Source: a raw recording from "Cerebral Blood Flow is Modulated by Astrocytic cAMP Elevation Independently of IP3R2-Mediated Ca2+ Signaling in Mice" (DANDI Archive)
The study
Astrocytes wrap the brain's blood vessels. The authors ask whether raising astrocyte cAMP changes vessel diameter, and whether this needs calcium release through the IP3 receptor type 2. In test mice, astrocytes express bPAC, an enzyme that makes cAMP under blue light.

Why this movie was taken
It is one of many recordings, from the control group compared with bPAC mice; the record does not say exactly what controls express in place of bPAC. Male C57BL/6j, 11 weeks, awake; somatosensory cortex from above, one-photon macroscope. Left: fluorescence of Pink Flamindo in astrocytes (brighter as cAMP rises); vessels are dark, single cells are not resolved. Right: smoothed change from the first 18 s (mid-grey none, white brighter, black dimmer; -12% to +12%). Blue light is on from 18.9 to 19.9 s; the even flash then is light leaking into the camera. The clip covers 0 to 119.2 s in 150 frames, about 0.8 s apart, each averaging 4 raw frames; it is an excerpt of a longer recording. Motion and bleaching are uncorrected; these and blood volume also change brightness. Scale not recorded; the picture may be rotated or mirrored.

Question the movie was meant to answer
Does cortical brightness or vessel appearance change after a blue-light pulse in a control mouse, and if so when and where?

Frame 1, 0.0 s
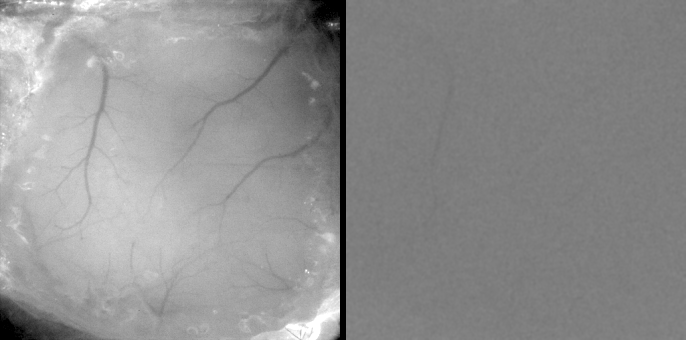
Astrocytes across this awake mouse's somatosensory cortex are at rest, before any light pulse. Their endfeet sheathe arterioles, capillaries and venules, so they sit between neurons and the smooth muscle and pericytes that set vessel calibre. In astrocytes generally, noradrenaline, adenosine and other Gs-linked signals drive adenylyl cyclase to make cAMP, which phosphodiesterases break down over seconds to minutes. Pink Flamindo reports that balance, summed here over many cells and their fine processes. Haemoglobin absorbs light, so blood-filled surface vessels stand out dark: several large trunks enter from the margins and taper into fine branches, though arteries and veins cannot be told apart by shape alone.

A blue pulse at about 19 s will activate bPAC in test mice. This control presumably lacks that cyclase, so it asks what light, arousal and spontaneous blood-flow changes do on their own.

For now the cortex is close to its own 18 s average: the change map is nearly uniform, which argues against any regional cAMP or blood-volume swing. The one exception is a faint dimming along the long trunk on one side, probably slightly more blood in that vessel or a small brain shift, rather than astrocyte cAMP. The resting fluorescence is uneven, but expression and illumination could explain that, so it does not map cAMP.

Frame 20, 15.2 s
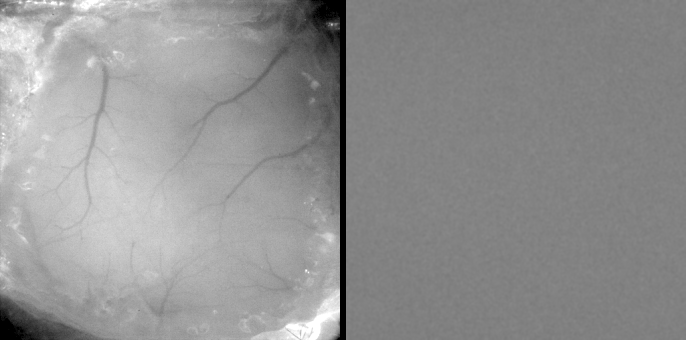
The cortex holds a steady resting state up to just before the blue pulse, with astrocyte cAMP production and breakdown apparently in balance across the field. No patch of cortex brightens or dims progressively, and the surface vessels keep their course and apparent calibre. The map is referenced to these same seconds, so flatness here means little fluctuation, not a particular cAMP level.

The faint dimming along the long trunk did not last. At 2.4 s the whole cortex was about 0.7% brighter, margins included, and the three trunks slightly more so; the trunks had settled by 3.2 s and the tissue by 4.0 s. Weaker repeats came at 5.6 s (again about 0.7%) and 14.4 s (about 0.4%). Lifts that reverse within a second or two, with vessels brightening more than tissue, fit a passing dip in blood content or a slight focus shift in an awake animal better than astrocyte signalling. Swings of this size, in tissue as well as in vessels, should therefore not be counted as a light response later.

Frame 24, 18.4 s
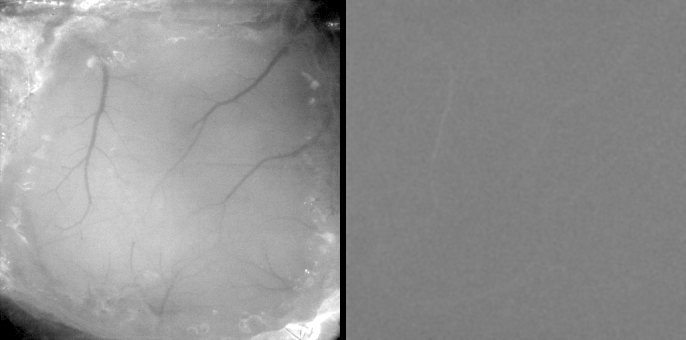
The cortex stays at rest until the last moment before the pulse, when the blood columns of the surface trunks brighten faintly. From 16.0 to 17.6 s the whole map lies evenly about 0.3-0.5% below its average, within the usual flicker, so no regional rise in astrocyte cAMP is building. At 18.4 s a thin bright line follows the long trunk, with weaker traces along the other two, while the tissue is only back at baseline; at 2.4 s the tissue had risen as well.

Slightly less haemoglobin in the vessels, from a passing dip in blood content, would let more light through; a slight focus shift could look the same, and the trunk's calibre does not visibly change. An astrocyte cAMP rise should instead spread through the parenchyma. This is probably another spontaneous fluctuation. Leaked blue light is unlikely, because it would lift the whole field rather than single vessels.

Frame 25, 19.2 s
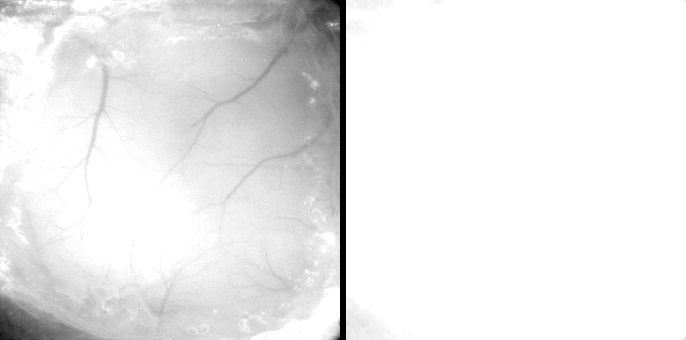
The cortex is now receiving its blue pulse, and for this moment astrocyte cAMP cannot be read. Within one 0.8 s frame the change map goes beyond its +12% limit almost everywhere, including the margins outside the brain tissue. A jump this abrupt and indifferent to tissue is the expected light leak. Astrocytes would need time to build up cAMP and should brighten mainly where they express the sensor.

In a bPAC mouse this light would switch on the cyclase; here, if the cyclase is absent as presumed, it should leave astrocyte cAMP production largely alone. Blue light might still act in other ways, through slight warming, arousal if the animal sees it, or direct light-induced vessel relaxation, which has been reported in other work.

The surface trunks stay dark along the same courses with no obvious calibre change, though glare hides some fine branches. Any real response must be judged once the light is off.

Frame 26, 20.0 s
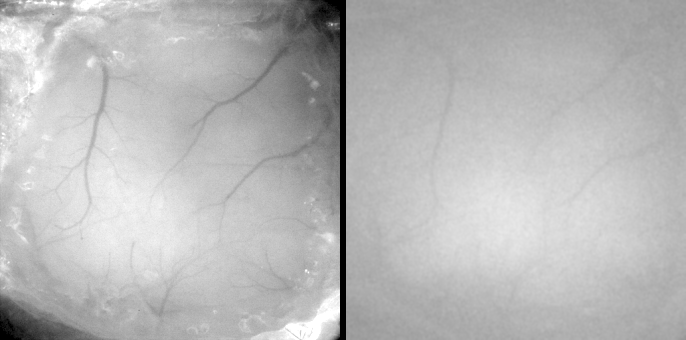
The cortex is coming out of the blue pulse, but the brightness still present does not yet show an astrocyte cAMP rise. The glare has collapsed within one frame, so most of it was leaked light. The change map remains above baseline everywhere, including the margins, and most strongly in the same central-lower region where the glare was most intense. That match, this close to the nominal light-off at 19.9 s, is best explained by the tail of the pulse being averaged into this frame.

A second possibility is brief photoactivation of Pink Flamindo itself, since blue light can brighten some related mApple-based sensors without their ligand. Whether the excess vanishes or fades over the next frames should help separate these.

The trunks now appear slightly darker than surrounding tissue in the map. Haemoglobin absorbing part of the added light would do that without dilation, and vessel courses and calibres show no clear change.

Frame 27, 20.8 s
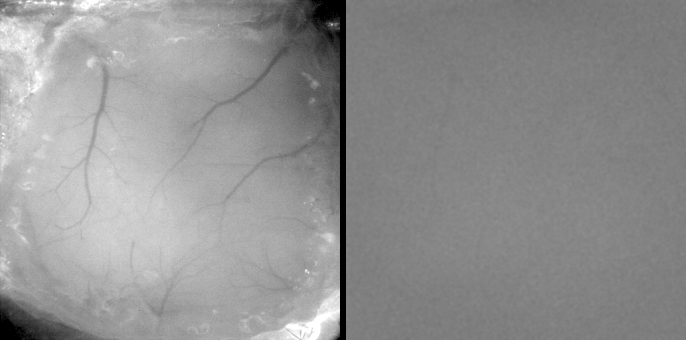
With the blue light off, the cortex is back almost to its pre-pulse state, and astrocytes show no clear cAMP rise about a second after the pulse. The excess seen at 20.0 s has fallen from about 7% to 0.4% within one frame. A diffuse lift of about 0.7% remains in the central region where the glare was strongest. It is too weak and too closely matched to the illuminated patch to suggest an astrocyte response. Camera lag or briefly photoactivated Pink Flamindo would leave such a trace: the related mApple sensor R-GECO1 relaxes with a half-life of 0.6-0.9 s after blue light (PMC3586699), although Pink Flamindo itself brightened little in cultured cells (PMC5544736). Phosphodiesterases would probably not clear a large, field-wide cAMP rise that abruptly, so leaked light explains most of the earlier brightness best.

The dark trunk traces have nearly faded from the map along with the light, supporting absorption by haemoglobin rather than dilation, and the vessels keep their calibre. Arousal, warming or direct vessel relaxation could act over the following seconds, so this rules out only a large, immediate effect.

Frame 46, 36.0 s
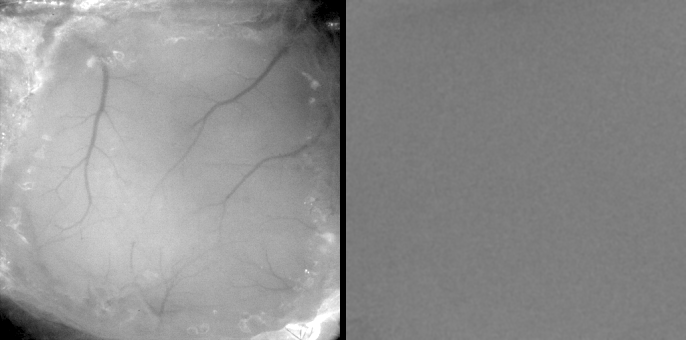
Through the 16 s after the light, the control cortex stays at rest: astrocytes show no sustained cAMP rise and the vessels no lasting dilation. The slight central lift has gone by 21.6 s. This window is informative because lit bPAC acts fast: in neurons, cAMP-gated currents peaked about 1 s after a brief flash and took about 10 s to fall by half (PMC8522238). In a bPAC mouse of this same study the cortex was already about 15% brighter by now-comparable times (2 s after light onset) and still about 12% up at 36 s. Here the parenchyma stays between about -0.4% and +0.2%. It is perhaps a touch dimmer than at 20.8 s, but a shift this slight and even could be bleaching or a little more blood volume.

The long trunk brightens faintly at 23.2 s and again at 28.8 s, when a neighbouring trunk joins weakly, and is nearly flat between and afterwards. These episodes match those before the pulse, so they look spontaneous. Their sign also opposes dilation, in which added haemoglobin should darken the vessel. Light-evoked relaxation or arousal hyperaemia, usually evident within a few seconds, is therefore not apparent; the trunks' apparent width stays within about 2% of baseline on average.

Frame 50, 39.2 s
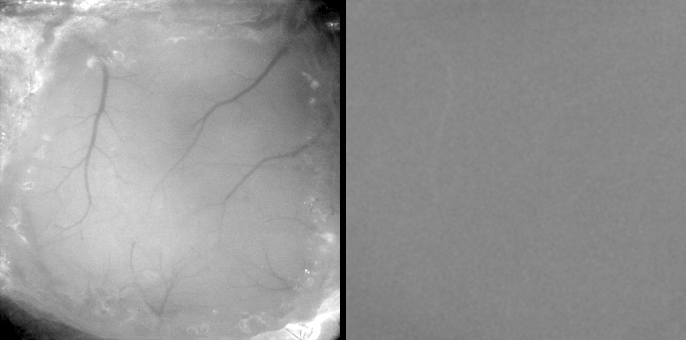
The cortex goes through another small vessel-led fluctuation, probably a brief loss of blood volume rather than a clear astrocyte cAMP rise. The long trunk begins to brighten faintly at 36.8 s and is clearer at 37.6 s. By 38.4 s a neighbouring trunk shows a weak trace and the whole map has lifted by roughly 1%. At 39.2 s the lift remains while the trunk stands out less.

Mild arterial constriction would fit: less haemoglobin in the trunk first, then in the tissue bed. Spontaneous vasomotion does this in awake mice, but brain motion could also contribute, and no trunk visibly narrows. Arousal-driven noradrenaline could raise astrocyte cAMP too, so whether the tissue lift outlasts the vessel trace matters.

The start, about 17 s after the light, and the resemblance to pre-pulse episodes argue against a light response. The rebound also makes bleaching a poor explanation for the slight dimming at 33.6–36.0 s.

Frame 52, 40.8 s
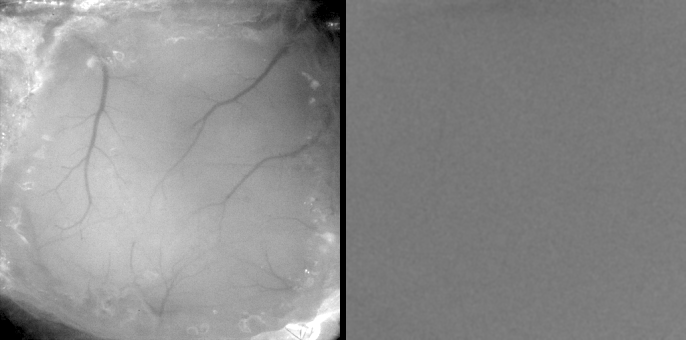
The cortex reverses its brief lift, most likely because blood is refilling the surface vessels and the tissue bed, perhaps as constricted arterioles relax. The map falls from about 1% above baseline at 39.2 s to near baseline at 40.0 s and slightly below it at 40.8 s. The bright trace along the long trunk fades with it, leaving at most a barely visible dark one, as added haemoglobin would.

This answers the question left open at 39.2 s: the tissue lift did not clearly outlast the vessel trace, and it vanished within about a second, probably too fast for phosphodiesterases to clear a field-wide astrocyte cAMP rise. The dimming is so even that a lamp fluctuation could contribute, and a darker band along one margin could reflect brain motion. No trunk visibly widens. Starting about 20 s after the light, the dip could begin a spontaneous or arousal-linked hyperaemia, but only if it deepens or lasts.

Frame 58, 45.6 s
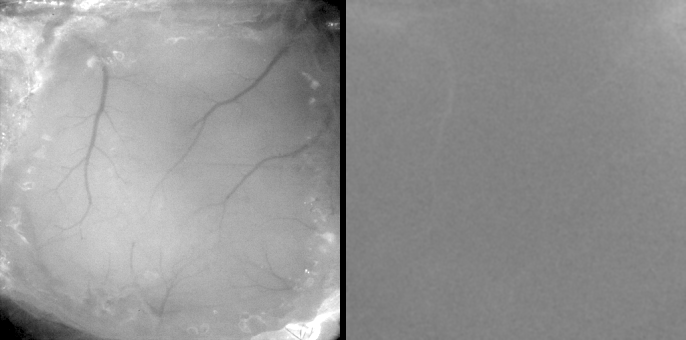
The cortex swings back from its small dip into another vessel-led brightening, so the hyperaemia considered at 40.8 s did not develop. From 41.6 to 44.0 s the tissue stays about 0.3-0.8% below baseline without clearly deepening. At 44.8 s the map lifts to baseline and the long trunk brightens faintly. By 45.6 s that trunk is clear, a second trunk shows a weak trace, and the tissue is only about 0.4% up.

Less blood in the trunks and tissue bed would explain this, as at 36.8–39.2 s, probably through spontaneous vasomotion. What is new is a stronger, diffuse brightening, about 3%, at the margin where the second trunk enters. The edge that held a dark band through 44.0 s has also turned about 1% bright. Such edge-weighted reversals suggest the awake brain shifting or tilting, although emptying of larger vessels there is possible. An astrocyte cAMP rise seems less likely with this pattern, 25 s after the light, unless the parenchymal lift persists. No trunk visibly narrows.

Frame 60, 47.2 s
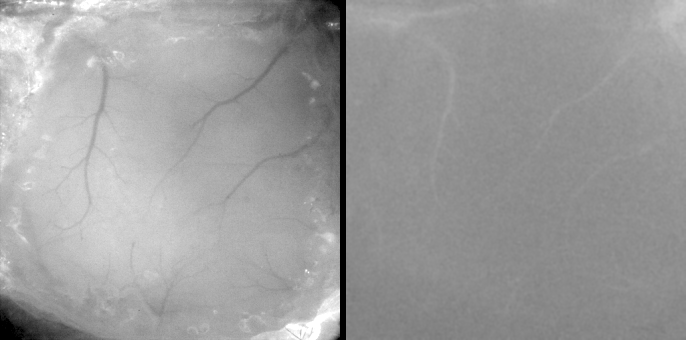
The cortex deepens its brightening into the most widespread fluctuation since the light pulse, probably because several surface vessels are losing blood volume together while the brain also tilts slightly. The long trunk strengthens first. By 46.4 s the second and third trunks show faint traces, and at 47.2 s all three stand out along much of their length, with weak traces in finer branches and the tissue about 1.6% above baseline.

Each trunk brightens as a single line without a dark partner edge, and all three lose roughly a tenth of their dark contrast with little change in width, so sideways motion alone does not explain them. Tilt or refocus still contributes: the margin where the second trunk enters is about 5% up, while the opposite, lower margin stays near baseline. Spread across separate trunks suggests a shared drive, such as arousal-linked noradrenaline constricting arterioles or a systemic circulatory change.

The tissue lift has now grown for over 2 s, but a noradrenaline-driven astrocyte cAMP rise is a poor explanation: in mouse cortex, 3-5 s of noradrenergic axon stimulation did not raise Pink Flamindo significantly, and more than 10 s was needed (PMC6981284). Haemoglobin loss and tilt fit better, and 27 s after the light any link to it is doubtful.

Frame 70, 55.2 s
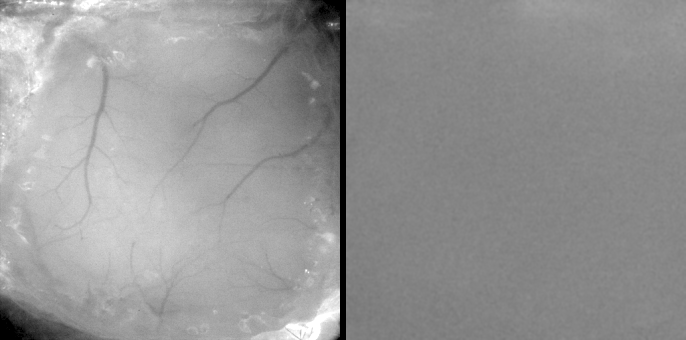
The surface vessels recover from the widespread brightening within about 6 s, probably as blood refills them, but the tissue stays brighter for longer. The second and third trunks have largely lost their bright traces by 48.8-49.6 s. The long trunk keeps one mainly near its root, barely visible by 51.2 s, when its distal part is already faintly dark. By 53.6 s a thin dark line marks that trunk, as a small overshoot in blood content would; by 55.2 s it has nearly gone.

The parenchyma peaks late, at about 1.8% near 50.4 s, is still 1.4% up at 51.2 s, and levels off about 0.6% above baseline from 53.6 to 55.2 s. So the tissue lift clearly outlasts the vessel traces. Slower capillary or venous refilling would do that, but the excess is strongest along the upper margin and near zero at the lower one, which points to a lasting tilt or refocus of the brain. A small astrocyte cAMP rise cannot be excluded.

From 48 to 51 s the long trunk's proximal half looks 3-6% narrower and recovers by 52–56 s. Slight constriction is possible, but only one edge moves in and the other trunks do not follow, so tilt may be enough. At 35 s after the light no change has been tied to it.

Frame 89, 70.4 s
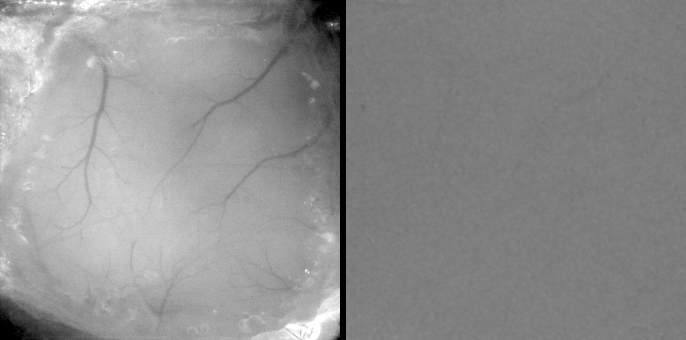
The cortex keeps a weak, even brightness for another ten seconds and then drifts toward slightly more blood. From 56 to 65 s the parenchyma stays about 0.4-1.4% above its pre-pulse average, highest at 56.8 s, and drops to baseline only at 66.4 s. The lift that began near 46 s therefore lasts about 20 s, long enough that a small Pink Flamindo rise cannot be dismissed. Yet the upper margin is brighter than the cortex throughout, and the lift starts with vessel and edge changes, so a held tilt or slow change in blood volume is more likely.

The vessels fluctuate on top of this. The trunks are faintly bright at 56.0-56.8 s and the long trunk faintly dark at 58.4 s. At 65.6-66.4 s all three trunks darken as the tissue loses its lift, which slight refilling would produce. The traces have gone by 68.0 s, and at 70.4 s the trunks darken faintly again with the tissue about 0.3% below baseline. Bleaching could add to the even dimming but would not pick out single trunks, whereas a small focus shift might. No trunk visibly widens, and changes this weak, 36-50 s after the light, cannot be tied to the pulse.

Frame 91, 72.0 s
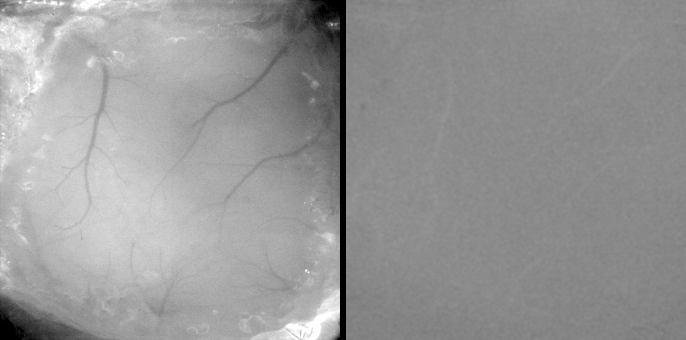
The cortex reverses its slight refilling within about 1.6 s, probably because surface vessels and the tissue bed again lose a little blood. The second trunk's faint dark trace has gone by 71.2 s as the parenchyma returns to about baseline. By 72.0 s the tissue is roughly 1% up, the long trunk carries a thin bright line, and the second and third trunks show weaker ones, with no visible narrowing.

The sign flips together in separate trunks and across the tissue, which suggests a shared drive, such as an arousal-linked or systemic circulatory swing, rather than local vasomotion in one vessel. A focus shift or small lamp fluctuation could contribute to so even a lift. The rebound also means bleaching alone cannot explain the dimming by 70.4 s.

Astrocyte cAMP could add to the parenchymal lift, but the vessel traces favour haemoglobin loss. About 52 s after the light, this looks like another spontaneous fluctuation unless the lift persists.

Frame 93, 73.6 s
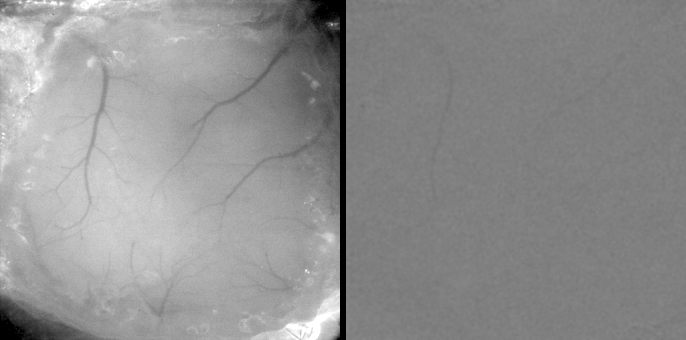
The cortex swings back toward more blood within 1.6 s, so the lift at 72.0 s was another passing fluctuation and not a lasting rise in astrocyte cAMP. The trunks change first: their bright traces have gone by 72.8 s while the parenchyma is still roughly 1% up. By 73.6 s the tissue is back near baseline, the long trunk carries a thin dark line along much of its length, and the second trunk shows a weaker one. Refilling of surface vessels and then the tissue bed would produce this order, although no trunk visibly widens and a one-frame lead is slim evidence.

The second trunk has gone from dark to bright to dark in about 3 s, faster than the roughly 0.1 Hz vasomotion typical of awake mice, so I leaned too heavily on vasomotion for these quick reversals. Breathing or heartbeat sampled too slowly, or small movements in focus, could contribute. Nearly 54 s after the light, nothing ties this to the pulse.

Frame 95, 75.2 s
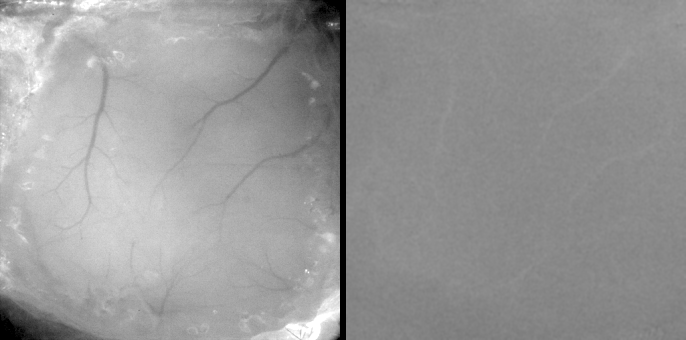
The cortex swings back toward less blood within 1.6 s, so the refilling at 73.6 s was as brief as the lift before it. The dark traces have essentially gone by 74.4 s, when the tissue is flat near baseline. By 75.2 s the parenchyma is roughly 1–2% up and the second and third trunks carry faint bright lines at least as clear as the long trunk's, with a weak trace in a finer vessel near the lower margin. No trunk visibly narrows.

Dark and bright phases have now alternated about every 1.6 s since 70.4 s, giving a cycle near 3 s. That is too quick for typical vasomotion, and probably too quick for astrocyte cAMP to rise and be cleared repeatedly. A circulatory oscillation, aliased heartbeat or breathing, or rhythmic focus movement would fit better, though two cycles are little to judge by. About 55 s after the light, no lasting response has appeared.

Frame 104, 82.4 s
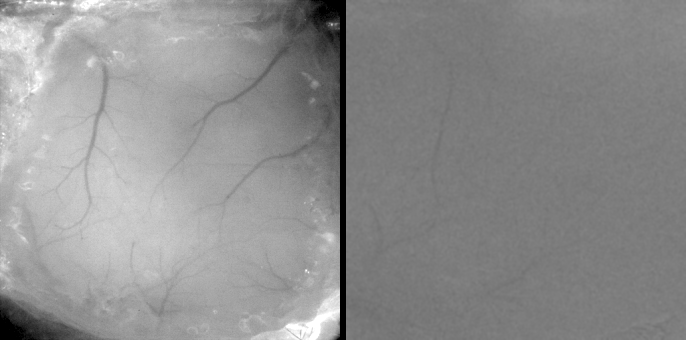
The cortex moves from slightly less blood to slightly more, but shifts of the brain in the focal plane probably make up much of this change. The parenchyma is about 1.7-1.9% up from 76.0 to 78.4 s, and the margin where the second trunk enters 3-4% up, much the same edge pattern as at 47.2 s. The long trunk first shows paired bright and dark edges (76.8-77.6 s), the signature of a small sideways shift, then turns faintly dark. By 80.0 s all three trunks and a side branch are clearly dark as the tissue falls. At 80.8 s they flip to faintly bright, the traces have nearly gone at 81.6 s, and at 82.4 s the long trunk darkens again with the tissue just below baseline.

The long trunk looks about 4-6% narrower along its proximal half from 76.8 to 82.4 s. Near 80.0 s it is darker and narrower at once, as a vessel coming into focus would be, so its darkening there need not mean added blood. Fine vessels near the lower margin also darken at 82.4 s, and one beside the long trunk's end stands out more sharply in the fluorescence; refocusing or tilt fits such sudden sharpening at least as well as local filling. The tissue lift lasting about 5 s weakens the regular 3 s cycle I proposed at 75.2 s. No trunk clearly widens.

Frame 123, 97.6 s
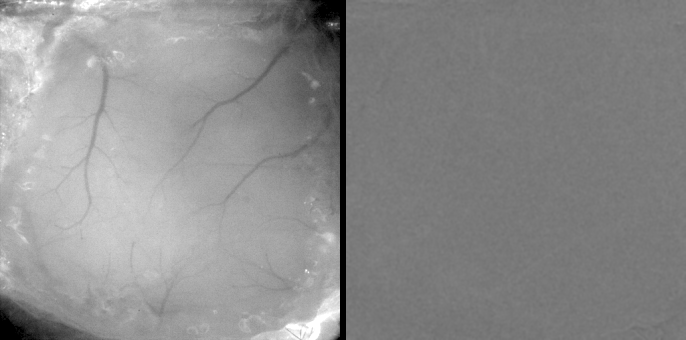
The cortex makes three small, brief swings toward more blood and ends the interval slightly below its pre-pulse brightness, with no sustained rise in astrocyte cAMP. The dark vessel traces have gone by 84.8 s. From 86.4 to 88.8 s the parenchyma is about 1% dim, with faint dark lines on the trunks; these fade by 89.6 s, and at 91.2 s the trunks are faintly bright. At 92.8 s all three trunks are dark with the tissue 1% down, reversed by 93.6-94.4 s. The deepest swing follows at 96.8 s, when the tissue is about 1.3% down and the long trunk darkens most. By 97.6 s the traces have gone and the tissue is about 0.6% below baseline.

The 92.8 and 96.8 s episodes are weaker, opposite-sign counterparts of the one at 47.2 s. Separate trunks filling together suggests a shared circulatory drive, although focus could contribute and no trunk visibly widens. The fine lower vessels hardly join in, and the one that sharpened at 82.4 s is faint again, which supports a passing refocus or tilt then. The rebounds show that bleaching is not the whole cause of the dimming, but the lower average brightness may include some. Nearly 78 s after the light, no lasting rise has emerged.

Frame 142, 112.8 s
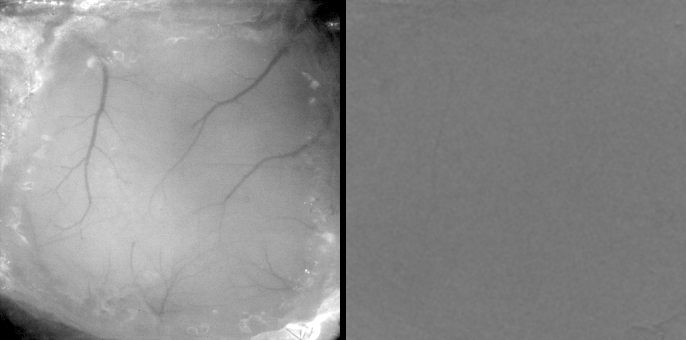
The cortex settles about 1% below its pre-pulse brightness, with small swings of blood content in the surface vessels and no rise in astrocyte cAMP. At 98.4 s the trunks are faintly bright and the tissue just above baseline. From 100.0 s they darken together, and at 101.6 s the tissue is about 1.5% down with all three trunks and a fine vessel near the long trunk's end dark. By 103-104 s the trunk lines have faded, yet the tissue stays about 1.0-1.4% down through 109.6 s, even at 104.8 s when the long trunk is faintly bright. At 110.4-111.2 s all three trunks brighten clearly and the tissue returns to baseline. By 112.8 s the long trunk is barely dark again and the tissue about 0.8% down.

Quick swings therefore still take trunks and tissue together, usually with the trunks slightly ahead, but the slower tissue dimming does not depend on trunk filling. Slow bleaching is a likely part of it: two other control recordings of this mouse also end about 2% below baseline. Slightly more capillary blood is another possibility. No trunk visibly changes calibre. About 93 s after the light, a small slow cAMP rise could be masked by this decline, but none is seen.

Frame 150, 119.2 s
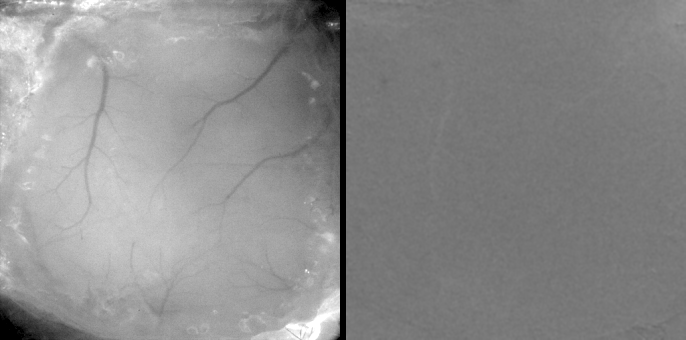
The cortex ends the clip with surface vessels still briefly gaining and losing blood and astrocytes showing no sustained cAMP rise. At 113.6 s the long trunk is dark and the tissue about 1.7% down, as slight filling would produce. By 114.4-115.2 s the sign has flipped: all three trunks carry bright lines, while the tissue recovers only to about 0.4% below baseline. The traces have nearly gone by 116.0 s. The tissue dims again to about 1.5% down at 118.4 s with hardly any vessel trace. At 119.2 s the long trunk brightens faintly and the second barely, with the tissue about 0.8% down; a diffuse brightening at the margin where the second trunk enters suggests some brain tilt.

Trunks and tissue move together in the first swing but not in the dip at 118.4 s. A circulatory swing fits, though focus shifts could contribute, and slow bleaching probably explains why the tissue now swings around a level about 1% lower than before the light. Nearly 100 s after the pulse, nothing resembles a lasting light-evoked rise. Very small calibre changes, or a slow cAMP rise offset by bleaching, could still escape this view.

